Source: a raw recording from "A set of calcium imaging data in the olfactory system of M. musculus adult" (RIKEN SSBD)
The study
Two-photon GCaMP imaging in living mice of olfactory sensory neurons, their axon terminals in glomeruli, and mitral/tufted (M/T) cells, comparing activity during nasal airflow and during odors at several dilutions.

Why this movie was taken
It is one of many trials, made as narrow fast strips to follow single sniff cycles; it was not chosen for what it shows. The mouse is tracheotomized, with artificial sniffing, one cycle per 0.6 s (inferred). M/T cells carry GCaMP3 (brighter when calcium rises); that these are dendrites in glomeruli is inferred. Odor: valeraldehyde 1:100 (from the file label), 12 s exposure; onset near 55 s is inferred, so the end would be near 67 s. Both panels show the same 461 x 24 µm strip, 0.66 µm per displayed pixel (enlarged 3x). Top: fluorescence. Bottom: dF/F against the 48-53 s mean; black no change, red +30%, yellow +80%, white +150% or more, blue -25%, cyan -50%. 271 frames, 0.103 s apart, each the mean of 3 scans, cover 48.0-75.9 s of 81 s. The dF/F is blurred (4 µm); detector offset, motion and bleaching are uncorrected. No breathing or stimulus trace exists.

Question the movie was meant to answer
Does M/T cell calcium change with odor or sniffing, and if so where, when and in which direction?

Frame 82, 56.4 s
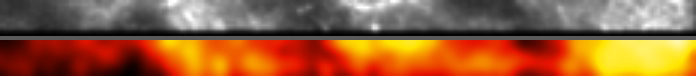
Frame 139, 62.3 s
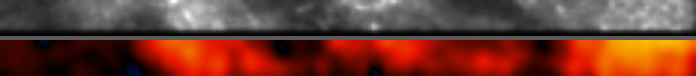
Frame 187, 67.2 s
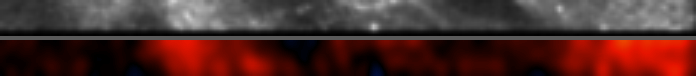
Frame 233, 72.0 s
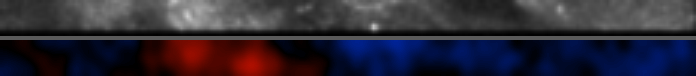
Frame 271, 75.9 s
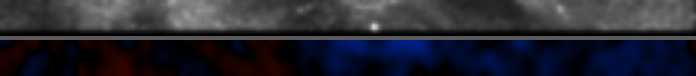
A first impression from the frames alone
One putative glomerulus keeps firing for 5-6 s after its neighbours lose the odor drive. Seen: mid-strip and the far tuft lose their pulses after about 66.9 s. The tuft beside mid-strip instead climbs from about +20% at 67.2 s to about +40% near 68.5 and 69.6 s. It still pulses, and reaches rest soon after 73 s. Its rise begins as mid-strip drops below baseline. Established: GCaMP3 decays in under a second, so the indicator alone cannot hold this signal. Inference: residual valeraldehyde may drive sensitive receptors, or the tuft may be released from inhibition by its silenced neighbour, or M/T firing may be self-sustaining. A rise after offset, rather than a slow fall, fits release or a non-monotonic dose response (less block or adaptation at lower concentration) better than simple washout. My notes record the same pattern, stronger, in three repeat trials.

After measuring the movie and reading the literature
One glomerulus grows brighter after odor stops
In four of four repeat trials, when the odor ended most of this strip of mouse olfactory bulb went quiet in under a second, while one probable glomerulus brightened for several seconds, still pulsing with each sniff but at a shifted point in the cycle; why is untested.

The cause could not be tested: there is no odor sensor, flow trace, dilution series, sensory-axon imaging or GABA block. What is seen is firm but narrow: one putative glomerulus, four trials, presumably one mouse.

When the odor ends near 67 s, mid-strip and the far tuft fall to or below baseline with time constants of 0.28-0.43 s. The tuft at x 170-280 rises instead, in 4 of 4 trials: 28 to 36% here, the weakest case, and 44 to 73, 38 to 66 and 28 to 52% in the others. Each rise lies outside what the same measurement gives during odor. It is higher than late in the odor, not always higher than ever: in this trial the peak (38%) is below an in-odor maximum of 46%. In trials 12 and 13 it also spreads into tissue on the near-end side.

The after-response pulses with the sniff, and the pulses change phase. Lag behind mid-strip's odor phase goes from 136-226 ms to 348-378 ms, a shift of 118-240 ms, outside the in-odor range in 4 of 4. Light leaking from the neighbours cannot account for all of it; the harshest subtraction leaves 84-174 ms. Two trials began shifting before offset, and a circular phase cannot strictly separate 'later' from 'much earlier'. Motion correction, frame averaging, blur and indicator decay do not explain the rise.

My preferred reading, inferred, is a falling residue of valeraldehyde driving a sensitive channel that the strong dose had depressed. Sniff locking, clustered half-falls and published dose-dependent adaptation in the most sensitive glomerulus (PMC8059884) fit. Against it, lag did not lengthen as the tuft's response shrank during odor, onset was strong, and neighbours cut off within about a sniff. Release from inhibition fits the timing in 4 of 4, but odor-off confounds it, and in-odor correlations vary in sign. Sustained firing paced by plain airflow stays open. The first reader's 'non-monotonic dose' idea is plausible, not shown.

Nearest opened work is PMC8059884, which reports glutamate signals returning slowly after offset; OFF responses in glomerular regions and mitral cells are also known. Left as new is the rise plus phase shift in an ON-responding glomerulus. The source paper was not found and the literature reached was partial, so novelty is provisional. Deciding tests: odor sensor at the nostril, axon imaging in the same glomerulus, a dilution series asking whether weak odor gives the shifted phase, and stopping airflow at offset.

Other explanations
1. Release from lateral inhibition (about 20%). For: the tuft rises at 67.5-67.8 s as mid-strip reaches baseline in 4 of 4. Against: detrended in-odor correlations are not consistently negative (tuft-far +0.29, -0.36, +0.85, +0.66; tuft-mid +0.31, -0.03, -0.34, +0.10), though trial 12 far and 13 mid are negative as release predicts; it also needs continuing excitation. Odor-off confounds the timing. Untested: GABA block.
2. Self-sustained or rebound M/T firing paced by plain airflow (about 15-20%). For: airflow continues; mitral OFF responses are known; the within-odor lag result above leaves room for it. Against: pre-odor airflow modulation of the tuft is only 2-4%. A gain change is not excluded. Untested: stopping airflow.
3. Full odor lingering (below 5%): neighbours fall with 0.28-0.43 s constants.
4. Indicator decay, motion, focus, bleaching or processing (below 3%).
5. Unrecorded change in sniff flow at odor-off (about 5%): rate is unchanged (1.625-1.67 Hz), amplitude is unknown.

All percentages are judgments.

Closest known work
Nearest opened: PMC8059884 (Moran 2021). Same: M/T dendrites in mouse glomeruli; 'prolonged increases that returned slowly to baseline after odorant offset' in some glomeruli; most sensitive glomerulus adapts more at high dose. Left as new: in one glomerulus, calcium rises after offset above its late-odor level and its sniff phase shifts.
- PMC3578271 (opened): OFF responses in 3% of juxtaglomerular cells and 2% of glomerular regions; synthetic dye in mixed neuropil, a separate class from ON.
- PMC4219419 (opened): mitral cells occasionally show off-responses, none in almost 1000 eTC-odor pairs; somata, no sniff phase.
- PMC3610170 (opened): offset responses from sniff bursts; here sniff rate is fixed.
- PMC6597857 (opened): some mitral responses outlast sensory input, within single inhalations.
- PMC7073388, PMC4585128, PMC8127944, PMC5517565, PMC8578712 (opened): passages read did not show it.
- Patterson 2013 (odor afterimage) and Lecoq 2009: leads from memory and citations, not opened. The first could reduce the novelty further.

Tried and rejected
- Motion: drift is below 1.2 px in trials 11 and 14, up to 8 px in 12 and 4 px in 13; correction keeps the rise. Trial 12's climb from about 63.5 s is not used as evidence.
- Mixing of neighbour light into the tuft: could fake a phase shift when neighbours go silent. Subtracting gap signal or mid-strip signal keeps the post-offset phase later in 4 of 4; the most severe (0.5 x mid) shrinks it to 174, 89, 84 and 144 ms. Loss of such light would lower, not raise, the tuft.
- Averaging: 3-scan frames (0.103 s) blur pulses equally before and after. The 4 µm blur and color scale were bypassed; the gray panel is itself lightly smoothed. The 48-76 s excerpt cannot create the step, but hides the return after 76 s and any earlier odor history.
- Indicator decay: rejected by neighbours.
- Pre-odor tuft airflow phase (51, 403, 302, 9 ms) too weak to use.
- Neighbour undershoot not read as inhibition: bleaching is uncorrected.

